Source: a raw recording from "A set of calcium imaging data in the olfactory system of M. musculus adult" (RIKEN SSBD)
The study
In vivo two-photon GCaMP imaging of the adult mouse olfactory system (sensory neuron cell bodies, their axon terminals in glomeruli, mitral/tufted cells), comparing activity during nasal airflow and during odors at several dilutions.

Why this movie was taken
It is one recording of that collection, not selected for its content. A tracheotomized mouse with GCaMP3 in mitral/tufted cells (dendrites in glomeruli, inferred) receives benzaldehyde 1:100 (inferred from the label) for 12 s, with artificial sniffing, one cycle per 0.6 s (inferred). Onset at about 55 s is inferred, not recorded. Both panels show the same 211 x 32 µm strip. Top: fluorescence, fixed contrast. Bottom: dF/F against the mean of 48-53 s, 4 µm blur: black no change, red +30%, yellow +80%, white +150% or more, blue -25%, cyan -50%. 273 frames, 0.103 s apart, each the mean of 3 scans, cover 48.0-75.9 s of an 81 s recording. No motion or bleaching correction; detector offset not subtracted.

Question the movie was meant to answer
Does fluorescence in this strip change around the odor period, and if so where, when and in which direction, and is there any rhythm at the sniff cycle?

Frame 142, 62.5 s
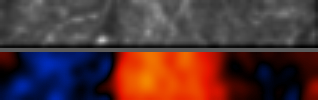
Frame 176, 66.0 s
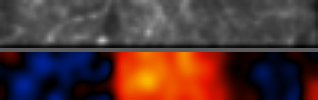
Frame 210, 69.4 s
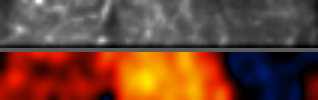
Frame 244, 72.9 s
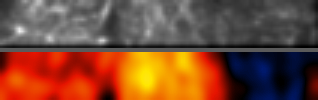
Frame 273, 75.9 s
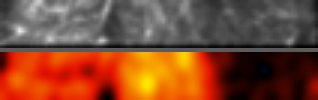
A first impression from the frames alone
Middle territory switches from a sniff-locked to a steady response near odor offset and stays up for about 9 s. During the odor the middle signal swings between about +40% and +60% once per sniff. Around 66.8-67.3 s it climbs to about +72%, loses the rhythm and is still near +60% at the end. The neighbouring tangle keeps swinging every 0.6 s throughout, an internal control that artificial sniffing continues and that this indicator can follow it. GCaMP3 decay cannot hold the level for 9 s, and odor lingering in the airstream would be expected to keep the rhythm. Inference: the input may become continuous (odor or product retained in mucus, prolonged sensory firing), or tufts may sustain themselves by recurrent excitation or lost inhibition. A gain in drive when the stimulus is removed is the unusual part. Exact valve closure is not recorded, and a small focus change may add to the slow part of the rise.

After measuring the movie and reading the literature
Smell response turns steadier when odor should end
In four of four recordings of one mouse olfactory bulb field, a patch of output-neuron branches pulsed with each artificial sniff during a 12 s odor, then, when the odor should have ended, rose within about a sniff and stayed high for at least 8 s with much weaker pulsing, while its neighbour still followed the sniffs.

Untested first: there is no odor or valve trace, no blank, no other odor duration and no sensory-axon recording, so the cause is inferred.

Mitral and tufted cells of the olfactory bulb usually follow the sniff. Here three neighbouring territories receive the same artificial airflow and the same benzaldehyde pulse, yet differ. The right one flares and collapses. The left one follows air alone and is damped by the odor. The middle one pulses once per sniff throughout the odor.

The observation holds, slightly narrowed. In the main movie the middle territory stepped from 0.78 to 1.09 at 67.2 s, within about one sniff, and its sniff rhythm fell from 0.155 to 0.017. In all four movies it stepped up and the rhythm fell, in 32 of 32 subregions. But the rhythm is weakened, not always gone: the drop is 2.6-3.8-fold in the first 4 s and larger later, and a residue at or above noise remains in three of four movies. The lasting level exceeds the odor peaks in three of four; in movie 16 it does not. The neighbour kept the same clock and grew stronger after the odor, though it had been damped during it. All four movies show one glomerulus, probably in one animal.

The step follows the first odor response by 12.0-12.1 s in four of four, although onset and sniff phase vary. It is tied to the odor pulse and very probably to its end.

Saturation and slow decay fail: the same zone was brighter earlier and still pulsed, and it can fall quickly. Movement and focus are minor: the pattern is unchanged, although a fixed bright spot rises 7-15%. Three-scan averaging leaves about six samples per sniff and cannot cause it. The excerpt stops at 75.9 s, so the duration is open.

I favour continuing sensory drive from odor retained in the nose or prolonged receptor firing, with relief from adaptation or inhibition. The late brightening of the collapsed right glomerulus fits wash-out, but its map also resembles the resting image, and the middle plateau hardly fades, which speaks against simple retention. Self-sustained tuft activity is a serious rival.

The source paper, inferred to be Iwata 2017, was not readable. The nearest paper opened describes tonic and slowly decaying glutamate input; off responses are also known. Persistent discharge and an odor afterimage are known by title only. What remains new is the change from sniff-paced to steadier at offset in one glomerulus, pending those papers. I score it as a new case of a known kind.

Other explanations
1. Self-sustained firing of mitral/tufted tufts (recurrent excitation, lost lateral inhibition). For: nearly flat plateau, weak rhythm. Against: no test here separates it from continued input. About 25%.
2. Sniff-locked inhibition cutting into a steady drive during odor, lifted at offset. For: plateau above odor peaks in 3 of 4 (1.05 vs 0.95, 1.02 vs 0.76, 1.06 vs 0.95). Against: symmetric waveform (skew -0.16 to 0.14) does not separate inhibition from excitation; movie 16 disagrees. About 12%.
3. Focus, movement or out-of-focus light. Against: step within about one sniff, drift at most about 2 px without a jump, image pattern correlation 0.98-0.99, and rhythm falls here while it grows next door. A small share is possible: the fixed bright spot rises 7-15% and mid-zone sharpness rises slightly. As the main cause, about 3%.
4. Indicator saturation or slow decay: early rhythm is larger at a higher level and fast falls occur. About 2%.
5. Some stimulus change at 12 s other than odor offset. No trace; about 3%.

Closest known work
Nearest paper opened: PMC8059884 (passages), glutamate imaging on mitral/tufted tufts. Same: tonic glutamate signals without breathing rhythm, increases that return slowly after odor offset, stronger adaptation at higher concentration, one glomerulus coupled for one odor and uncoupled for another. Left as new: one glomerulus passing from sniff-paced to steadier, with a step up, at the end of a single odor; not in the passages read.
PMC4219419 (opened, passages): 15 s odors; tufted cells adapt with no off responses in almost 1000 pairs, mitral cells occasionally show them. Differs: sniff locking not followed through offset in the passages read.
PMC3578271 (opened, passages): OFF responses in 3% of juxtaglomerular cells and 2% of glomerular regions, moving with odor duration. Differs: transient, other cells, no loss of rhythm reported in passages read.
PMC3610170 (opened, passages): apparent offset responses from sniff bursts in awake mice; unlikely here, the clock is fixed.
PMC7378796 (opened, passages): sniff locking of sensory and mitral/tufted signals; no offset switch in passages read.
Not opened: PMC3761593, Patterson 2013, odor responses that 'persist as an odor afterimage' (failed; title in PMC5719977), and Matsumoto 2009, 'Odor-induced persistent discharge of mitral cells' (title). By title these may already report the persistence, and possibly the loss of rhythm.

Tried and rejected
Saturation at the plateau and slow decay. Movement or focus jump as the main cause. Repeated frames (none). Artificial sniff stopping (neighbour grows, phase kept). A shift of sniff frequency (best frequency near 1.67 Hz still falls). Parts of the zone cancelling each other (32 of 32 subregions fall). Waveform shape as a test for inhibition (uninformative). The sniff is sampled about 6 times per cycle, so averaging 3 scans cannot remove a rhythm that the same processing shows before the step and next door. The excerpt hides the last 5 s, not the step. Display: no saturated middle-zone pixels. Unknown black level can scale dF/F but cannot create a step or a drop in rhythm. Out-of-plane activity in a single optical plane remains possible.

